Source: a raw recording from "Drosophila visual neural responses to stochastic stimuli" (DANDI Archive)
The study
The authors image neurons in the optic lobe of living fruit flies by two-photon microscopy during visual stimulation. T4 (light edges) and T5 (dark edges) cells are direction-selective. The study alters ion channel expression in single cell types to ask how input timing affects the speed tuning of motion detection.

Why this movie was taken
It is one of many recordings, not chosen for what it shows. By its label it is a genetic control: a female with a cac RNAi transgene but no target cell type. T4 and T5 express GCaMP6f, brighter when calcium rises. Left: fluorescence, fixed contrast. Right: dF/F against each pixel's 25th percentile in the clip, from -36.2% (black) to +332.5% (white), dim pixels damped. It covers 0 to 59.69 s in 195 frames, about 0.31 s apart, each averaging 4 raw frames, so faster changes are blurred. Times assume 13 Hz; the series header says 3 Hz, taken to be an error. Only raw frames 1-780 of 12762 are included. Scale and stimulus times are not recorded. Stored frames appear motion-corrected, which can leave black margins and jumps, so edges are unreliable; stripes or uniform flicker are probably stray stimulus light.

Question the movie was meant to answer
In this control, does calcium in T4 and T5 cells change during the session, and if so where and when?

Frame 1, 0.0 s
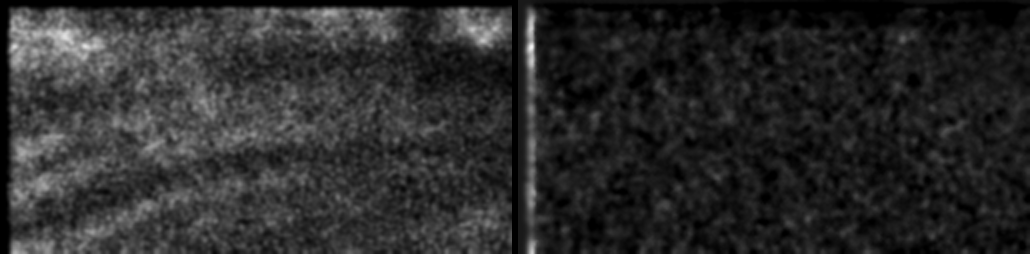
T4 and T5 cells are at or near resting calcium as the clip opens: dF/F is low and finely mottled across the tissue, with no terminal or group of terminals standing out. The one strong strip runs along the registered edge, so it does not report calcium. Resting GCaMP6f fluorescence shows oblique bands of neuropil separated by darker gaps, with brighter patches at the margins. These are probably layers of T4/T5 processes, perhaps axon terminals in the lobula plate, but single cells cannot be resolved.

In other work, T4 dendrites in the medulla and T5 dendrites in the lobula compare inputs from neighbouring points in the eye that arrive with different delays. Motion in a cell's preferred direction depolarizes it, voltage-gated channels open and calcium rises. Four subtypes send axons to four lobula plate layers, one per cardinal direction, so a moving pattern should light up particular layers.

The gene cac encodes the pore-forming subunit of the fly's Cav2 calcium channel, which drives transmitter release. Knocking it down in an input cell could change the timing of the signals T4 and T5 compare. Here the RNAi transgene has no driver targeting it, so channel levels should be about normal, and any responses provide the reference for knockdown flies.

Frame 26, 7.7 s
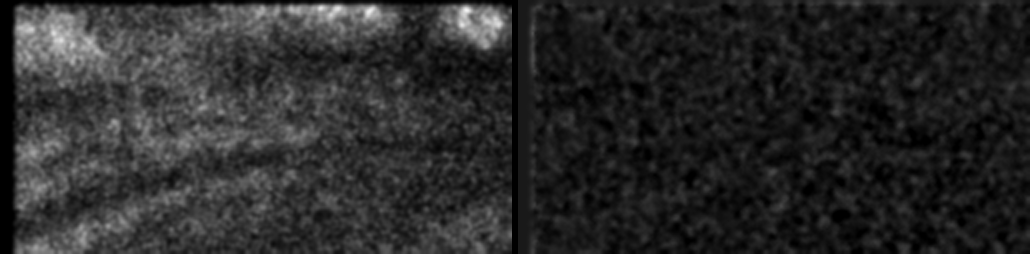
T4 and T5 calcium stays near rest through the first 7.7 s. No layer or group of terminals rises and holds above the fine dF/F mottle, which rearranges from frame to frame as noise does. The patches at the tissue margin look brighter in resting fluorescence than at the start, but they show no matching dF/F rise. They probably sit slightly differently in the field after a small movement of the brain. The strip along the registered edge comes and goes with that movement, so it still says nothing about calcium.

This quiet fits cells that have not received effective motion: in other work, T4 and T5 fire little calcium signal to a still or uniform scene, because their inputs must arrive in the right sequence to depolarize them. The screen was probably blank or static, but stimulus times are not recorded. Small or sparse responses could also be hidden, since the dF/F range is wide and the tissue dim.

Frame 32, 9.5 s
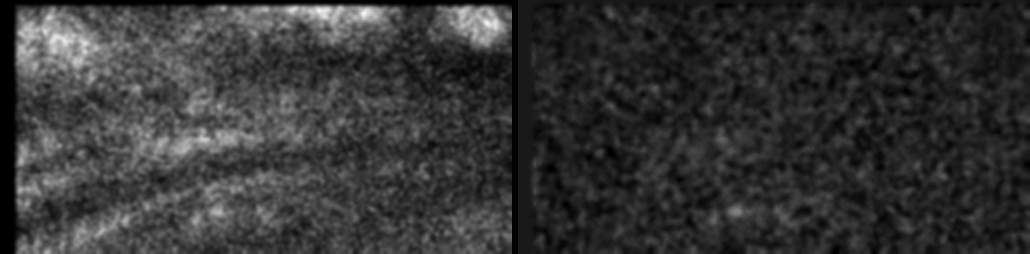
A small group of T4 or T5 processes is raising its calcium just as the visual scene begins to change. From about 8.6 s the whole field brightens by the same absolute amount in bright bands, dim gaps and tissue margin, which marks it as stray light from the stimulus screen rather than calcium. Other control flies of this dataset show the same rise at the same time, so the screen was probably becoming brighter.

On top of that background, a compact patch beside the lower oblique band stands out in dF/F from 9.2 s and holds at 9.5 s, at roughly a third above rest. The band across the dark gap rises by about a quarter over the same frames. Both exceed the noise, and the bright marginal patches show no matching rise, so neither brain movement nor stray light explains them.

Calcium is therefore probably entering a few cells through voltage-gated channels as their inputs depolarize them. A light edge entering part of the eye would do this, and would favour T4, but the stimulus itself was not recorded. The response is still small and needs to continue.

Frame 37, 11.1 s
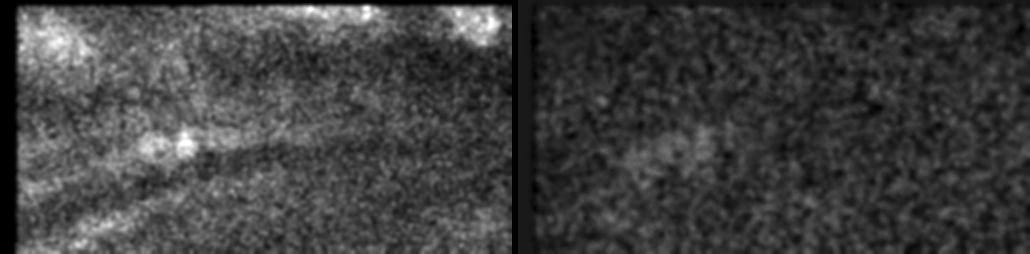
A few T4 or T5 processes in the band above the dark gap raise their calcium abruptly, stepping up from the weak rise that began at 9.2 s. This stretch of band stays about 20-35% above rest through 10.8 s, then doubles at 11.1 s as two compact, neighbouring spots stand out in GCaMP6f fluorescence and dF/F climbs around them and further along the band. The tissue barely shifts, so movement is a poor explanation.

The two spots are probably terminals or small clusters of them, loaded as depolarization opens voltage-gated calcium channels. The step within one 0.3 s frame fits fast synaptic drive, reaching these cells more strongly than before. The screen light is still rising, which favours a visual response over spontaneous activity, and the confinement to one band would fit one direction subtype viewing a small part of the eye.

The earlier patch below the gap fades from 9.8 s and is gone by 10.5 s, while a weaker one appears briefly a little further along the same tissue at about 10.5-10.8 s. Calcium there probably rose in a few cells for about a second.

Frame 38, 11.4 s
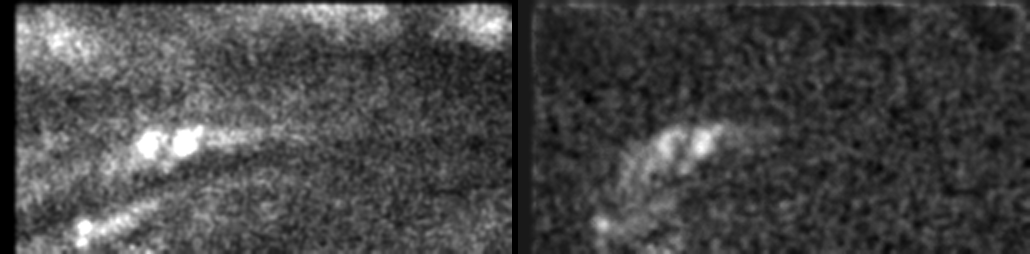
T4 and T5 terminals are now clearly responding: the calcium rise that stepped up at 11.1 s has grown for a second frame and spread. The two neighbouring spots in the upper band brighten strongly, and dF/F there climbs well above the mottle. A weaker rise extends along the band to both sides, and a compact spot with a faint stretch of process lights up in the band across the dark gap. A thin edge line shows slight movement, but the far tissue brightens only by the uniform stray light, so neither movement nor screen light can explain so local and large a rise.

Growth over about 0.6 s probably reflects sustained synaptic drive, with calcium entering faster than it is cleared, plus GCaMP6f's own lag. The response is no longer confined to one band, which weakens the single-subtype reading. If the bands are lobula plate layers, two subtypes with neighbouring receptive fields may be active, as changing or intermediate motion directions could cause. The response falls within the brightening of the screen, so a light edge crossing part of the eye is the likeliest cause, and T4 the likelier cell type, though no stimulus record confirms it.

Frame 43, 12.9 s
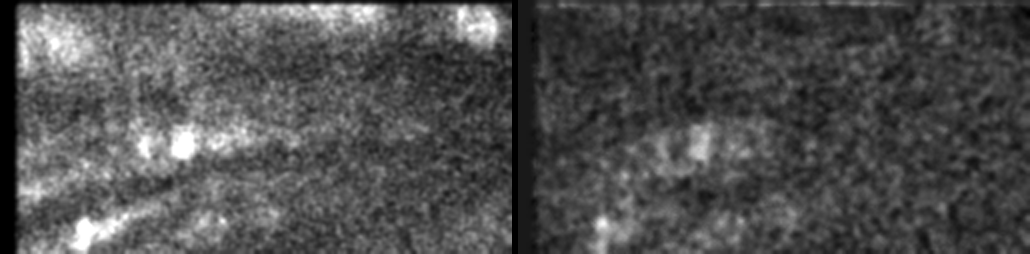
The upper-band T4/T5 terminals pass their calcium peak and start to recover. Their dF/F is highest around 11.7 s, still strong at 12.0 s and roughly half that by 12.3 s. Such a fall within about half a second suggests that synaptic drive dropped, letting pumps and buffers clear calcium while GCaMP6f lags slightly behind. At 12.9 s one of the two spots brightens again by about a third or more, and the band just beyond it brightens too. The rise survives alignment of the frames, so these cells were probably driven a second time, briefly.

The compact spot across the dark gap follows a slightly later course: it strengthens at 12.0-12.3 s as the upper pair fades, and is still high at 12.9 s. Separate timing argues against one shared movement artifact and suggests different cells, probably driven by another place or direction of motion. Below that band, patches further along the tissue also rise clearly at 12.9 s, the first sign of activity there since about 10.8 s. Most of the remaining tissue shows only the uniform rise of screen light, so activity remains local.

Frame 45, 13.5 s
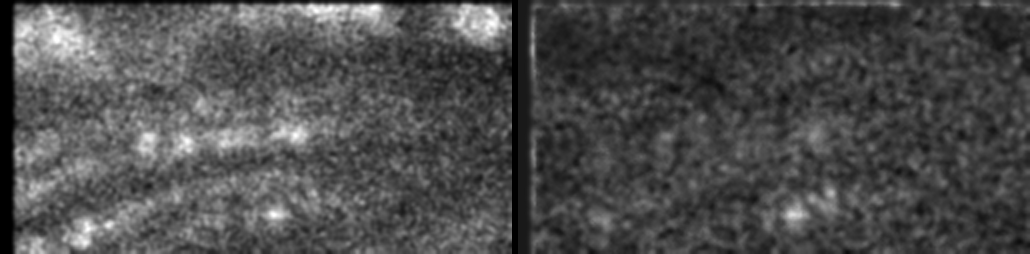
Activity is passing from one set of T4/T5 terminals to others further along the same tissue. The upper pair loses about half its dF/F between 12.9 and 13.2 s and falls further by 13.5 s, and the compact spot across the dark gap declines more slowly, so calcium is clearing as their drive ends. The spots remain in place in GCaMP6f fluorescence and are simply dimmer, which argues against movement.

Meanwhile, a cluster below the lower band strengthens at 13.2 s and again at 13.5 s, when one terminal-like spot dominates at more than twice its resting level. The upper band also brightens further along, rising to about 60% above rest at 13.5 s directly across from this cluster. Activity is therefore moving the same way on both sides of the dark gap, while the screen light is still rising towards its plateau.

The lobula plate maps the eye in an orderly way in other work (PMC5582866), so this displacement probably means that the effective stimulus reached a neighbouring part of the visual field. A moving light edge would do this in both bands together; successive local stimuli could also do so.

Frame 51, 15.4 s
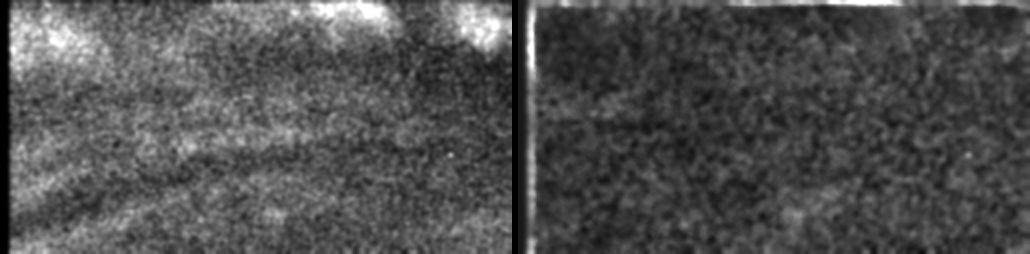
The T4/T5 terminals below the lower band stay active for about another second and then recover, ending this bout of activity. From the dominant spot at 13.5 s, the calcium rise extends at 13.8 s to neighbours lying parallel to the band, and the cluster peaks at 14.2-14.5 s at about 2.7 times its resting fluorescence. Sustained synaptic drive to adjacent cells of one layer would explain this, with calcium entry roughly balancing clearance. The upper band keeps a weaker rise directly across from it, and its centre of activity shifts a little further along as the first-lit stretch returns to rest.

By 14.8 s the cluster is dimmer and more diffuse, only one spot stands out at 15.1 s, and by 15.4 s that spot retains about 40% of its peak. Calcium is probably being cleared as drive falls.

Over the whole bout the upper band was active at three successive sites and the tissue below the gap moved in parallel. The screen light stopped rising at about 13-14 s, shortly before the decline began. Both features fit a light edge that crossed these cells' part of the eye and then passed on, though successive local stimuli are not excluded.

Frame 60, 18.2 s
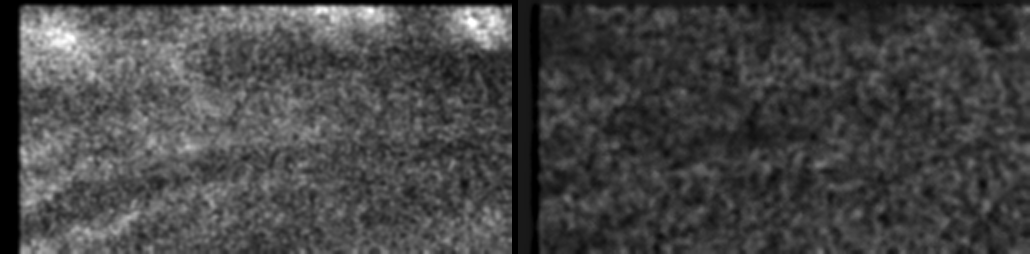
T4 and T5 terminals are back at resting calcium, and the bout that ran from about 9.2 to 16 s is not renewed. The last remnant below the lower band fades over 15.7-16.0 s and is gone by 16.3 s. After that, dF/F shows only shifting mottle, and neither the upper pair nor the lower cluster rises again. A weak brightening along the lower band at 17.8 s does not hold at 18.2 s, so I do not count it as a response.

The dF/F background is still raised evenly across the tissue compared with the first seconds. It is the same absolute amount in bands, gaps and margin, so it is stray light from a screen that is now steadily bright, not calcium held above rest. The bands of resting GCaMP6f fluorescence persist, so the processes are still in view.

Excitatory drive has therefore probably stopped because the scene is bright but no longer changing. T4 and T5 signal moving edges rather than steady light in other work, so silence under constant brightness is what they should show, with calcium cleared to baseline.

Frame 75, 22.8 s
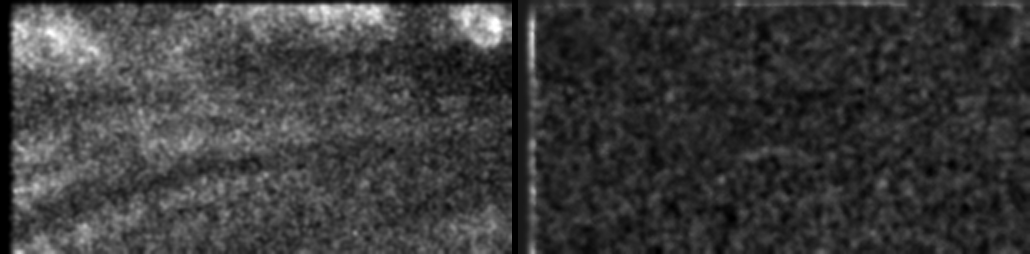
T4 and T5 calcium stays near rest, extending the quiet period to about six and a half seconds after the earlier bout, even though the scene has begun to change. From about 20.5 s the stray screen light falls, by roughly half by 22.8 s, so the screen is getting darker. The sites of the upper pair and lower cluster show no dF/F rise during this, while the bands of resting GCaMP6f fluorescence remain in view.

A spreading dark edge would be expected to drive T5 cells. In other control flies of this dataset local responses do appear during the same dimming, mostly from about 23 s, so the silence here may still end, or the dark edge may not have reached the receptive fields in this plane.

Two faint features deserve caution. At 20.3 s a weak streak follows the border of the dark gap, but it is gone by 21.2 s. At 22.8 s a short, thin arc appears along the same gap, just as the edge strip becomes strong. A small shift moving brighter neuropil into the gap would raise dF/F in this way, so movement is the likelier cause, though a calcium rise in a thin T4/T5 process is not excluded.

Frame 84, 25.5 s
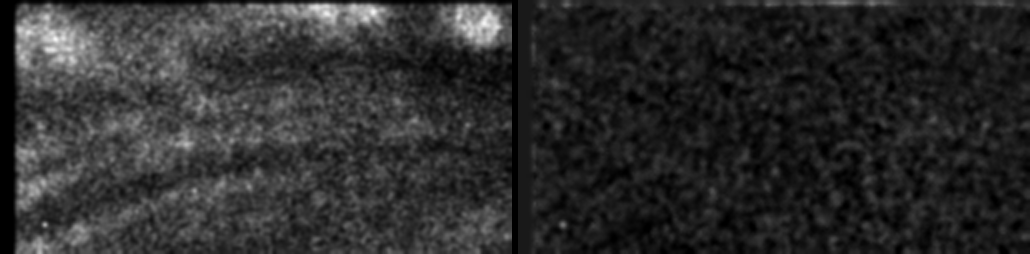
T4 and T5 calcium remains at rest while the screen finishes darkening, so the quiet period now spans about nine seconds. The stray light falls back by about 25 s to its level at the start of the clip. No site in the bands or below them shows a dF/F rise above the mottle as it does so, although the resting GCaMP6f fluorescence stays visible.

In other control flies of this dataset, local responses appear during this same dimming, at about 23-26 s. Their absence here suggests that the dark edge did not effectively drive the cells in this plane. T5 terminals here may lack the matching direction or position, or respond too weakly to be seen. The earlier bout, which accompanied brightening, is therefore more likely to have come from T4.

The thin arc at 22.8 s did not grow or persist: it is gone by 23.4 s. The edge strip stays strong until 24.0 s, so sideways shift alone does not explain the arc, and a very brief calcium rise, a different small movement or noise all remain possible. A faint streak at 25.2 s and a pinpoint near the tissue margin at 25.5 s each appear in only one of the frames, too little to count as responses.

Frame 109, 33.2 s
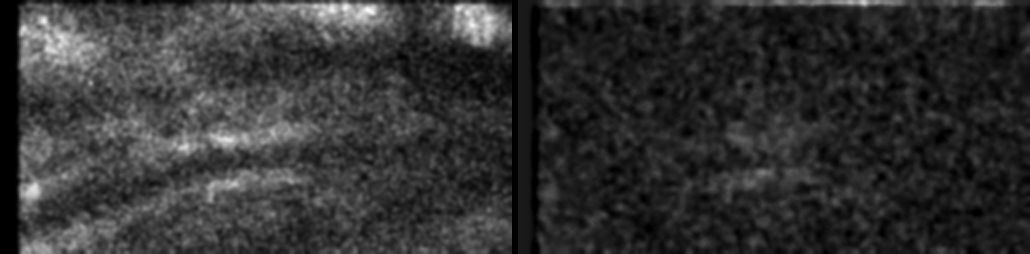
T4 and T5 processes on both sides of the dark gap are raising their calcium again, ending a quiet period of more than sixteen seconds. They stay near rest through 32.3 s. A weak rise appears in both bands at 32.6 s, strengthens at 32.9 s to about 50% above rest, and at 33.2 s facing stretches of the upper and lower bands are clearly brighter in GCaMP6f fluorescence and in dF/F. The rise holds over three frames and survives alignment of the field, so movement explains it poorly.

The stray screen light, dark since about 25 s, begins to rise again at about the same time, so the scene is probably brightening for a second time. Both bouts have now followed such a brightening, which favours a visual response over spontaneous activity and T4 over T5.

The active zones are elongated along the bands, so several neighbouring cells are probably being depolarized together. If the bands are lobula plate layers, which keep the eye's map in register in other work, two direction subtypes viewing about the same place may be sharing a local stimulus. The starting point also differs: the upper band is active first where the earlier bout ended, and the lower band itself responds rather than the tissue below it.

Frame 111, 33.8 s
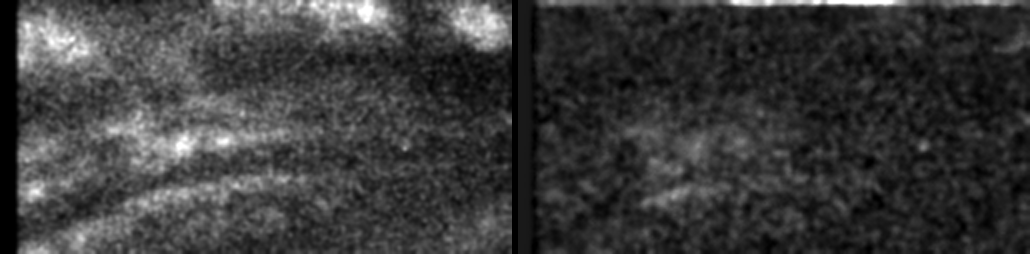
T4/T5 activity persists and its leading part travels along both bands, in the opposite direction to the first bout. In the upper band, the stretch that was active at 32.9 s returns nearly to rest by 33.8 s, while calcium rises at 33.5 s in compact, probably terminal-like spots further along, at the place where the first bout began. In the lower band the active streak moves the same way and at a similar pace, with its earlier end still partly raised. The shift along the bands is far larger than the small movement seen at the edge strip and marginal patches.

Parallel progress in the two bands fits a stimulus crossing neighbouring points of the eye, with newly driven cells loading calcium as earlier ones clear it. The reversed order suggests that the screen brightened from the other side this time, as a light edge moving in the opposite direction would cause. Calcium is also rising in a partly different set of terminals: the lower band now, the tissue beneath it in the first bout. If the bands are lobula plate layers, that would fit cells with different preferred directions. Successive local stimuli or a spontaneous wave could look similar.

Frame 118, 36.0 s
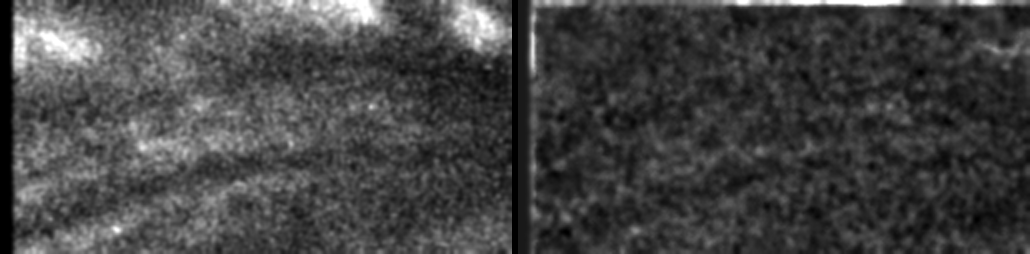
T4/T5 terminals on both sides of the dark gap reach their calcium peak and then recover together, ending this second bout. At 34.2 s the lower band's active streak strengthens and lengthens along the layer, while the upper band's rise is still diffuse. By 34.5 s several compact, probably terminal-like spots stand out in the upper band, at roughly 60-80% above rest. Both bands are at about half strength at 35.1 s, faint at 35.4 s and near rest from 35.7 s, apart from one small spot.

At any one site, rise and decay within about two seconds fit a short period of synaptic drive, followed by calcium clearance and GCaMP6f's own slower decay. The shared time course in the two bands favours common input to two sets of cells, probably two subtypes viewing the same place.

The centre of activity keeps creeping in the same direction to about 34.5-34.8 s, more slowly than before, so the reading of a travelling stimulus still holds. The screen light is still rising as the bout fades, which suggests that the edge has left the receptive fields in this plane before it has crossed the whole screen. The thin arc by the marginal patch at 36.0 s appears with a field shift and is probably movement.

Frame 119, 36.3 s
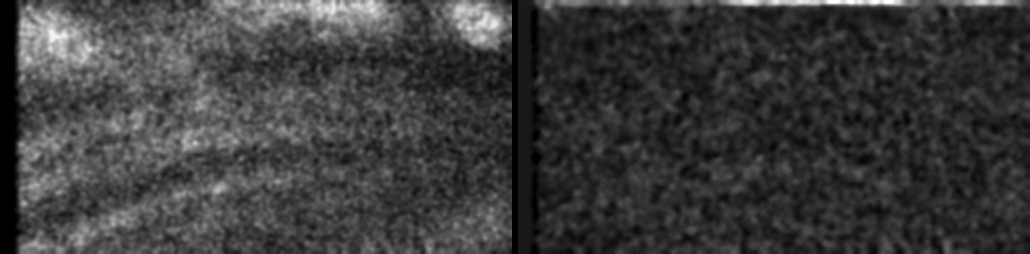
T4 and T5 terminals are back at resting calcium, so the second bout is over. The faint dF/F remnants still traceable along both bands at 36.0 s have sunk into the mottle by 36.3 s, while the bands themselves stay visible in resting GCaMP6f fluorescence. The processes are therefore still in view, and their calcium has probably been cleared by pumps and buffers now that synaptic drive has ended. The whole field also shifts and softens in this frame, which could hide a last weak remnant.

The thin arc by the marginal patch disappears in the same step as the field shifts, which supports reading it as movement rather than calcium in a process. The marginal patches dim and change outline together, without any dF/F response of their own, so displacement or a slight change in focus explains them better than a loss of calcium.

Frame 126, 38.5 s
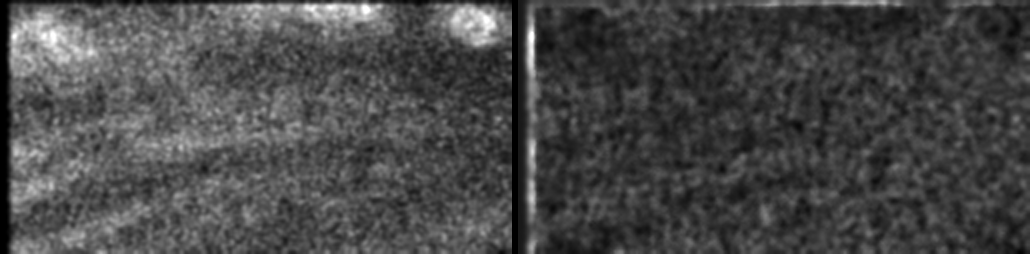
T4 and T5 calcium stays at rest for the two seconds after the second bout, with no rebound or late wave in either band. The facing stretches that responded at 33-35 s show only shifting dF/F mottle, while their resting GCaMP6f fluorescence and the dark gap between them remain visible.

The dF/F background nevertheless climbs evenly across the tissue and levels off by about 38 s. It adds the same amount to bands, gaps and margin, so it is stray light from a screen that is still brightening, not a broad calcium rise. Synaptic drive to these cells has therefore probably stayed low even though the stimulus was present, because the brightening part of the scene now lies outside their receptive fields.

At 38.5 s a weak streak follows the gap and a pinpoint appears below the lower band. The tissue has just shifted sideways, so misaligned band borders probably explain the streak, and one frame is too little to call either a response.

The marginal patches sharpen again by 36.9 s without a dF/F rise of their own, which supports reading their dimming at 36.3 s as displacement or defocus rather than calcium loss.

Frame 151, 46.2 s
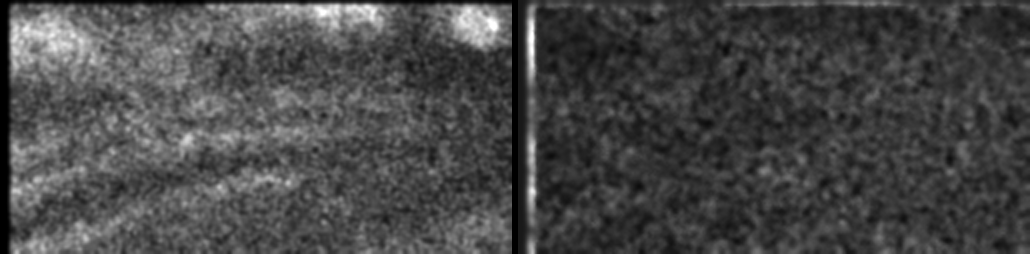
T4 and T5 calcium stays near rest for most of this interval, so the quiet period after the second bout now lasts about ten seconds. The terminals that responded at 33-35 s show only dF/F mottle through 45.5 s. The stray light is on a steady, high plateau, so the screen is probably bright and unchanging, and synaptic drive has stayed too weak to open many calcium channels. A response shorter than about a second could have been missed.

At 46.2 s the facing borders of the two bands look sharper and brighter in GCaMP6f fluorescence, especially the lower band beside the dark gap and one small spot in the upper band. A faint, patchy dF/F rise lies near the far end of that lower stretch, about 15-25% above rest and barely above the mottle. It began at 45.8 s and is confined to the stretch where the second bout started. The field was shifted similarly at 38.5 s without such brightening, so sideways movement alone explains it poorly, but a slight focus change could sharpen both borders. A few processes may be starting to load calcium, and only persistence or growth would make this a response.

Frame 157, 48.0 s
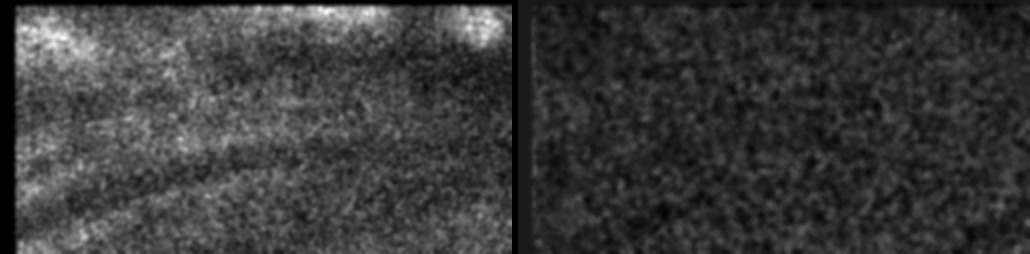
T4 and T5 calcium stays near rest, and the possible onset at 46.2 s does not develop into a response. The small spot in the upper band is lost by 46.5 s. The lower band's border beside the dark gap stays about 20% above rest at 46.5 s and half that at 46.8 s, then blends back into the band. By 47.7 s, dF/F shows only mottle along both bands.

From about 46.8 s the even background falls across all tissue alike, reaching roughly half its plateau by 48.0 s, so the screen is darkening for a second time. The weak rise came just before this fall. It could be a small response of a few cells, perhaps T5, to the first part of a dark edge, but it never grew as both bouts did, and a slight focus change or noise remains possible.

In other control flies of this dataset, clear local responses begin in the early part of this dimming. Here the cells in view stay silent, as they did in the first dimming at 20.5-25 s. Any dark-edge drive was probably too weak, or aimed at other directions or places in the eye, and the quiet period now spans about twelve seconds.

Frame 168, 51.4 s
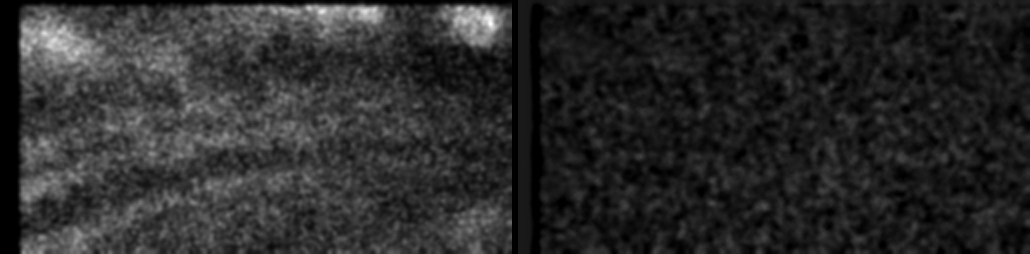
T4 and T5 calcium stays at rest as the screen finishes darkening, so the quiet period since the second bout now lasts about fifteen seconds. Neither the upper-band terminals nor the stretches facing them across the dark gap show a dF/F rise above the mottle, while their resting GCaMP6f fluorescence keeps them in view. For a second time, dimming of the scene fails to drive the cells in this plane, whereas both brightenings did. That difference points to T4 rather than T5 as the source of the bouts, although other directions or positions of a dark edge could also leave these cells silent.

By 51.4 s the dF/F background is lower than at 48.0 s across the whole tissue. The fall is the same absolute amount everywhere and returns to the level seen before 8 s and at 25-32 s, so it is stray stimulus light going out rather than bleaching, defocus or calcium falling in particular cells.

At 50.8 s the band borders beside the gap sharpen in GCaMP6f fluorescence much as they did at 46.2 s, but dF/F does not follow. This makes a slight focus change a likelier explanation for that earlier candidate too.

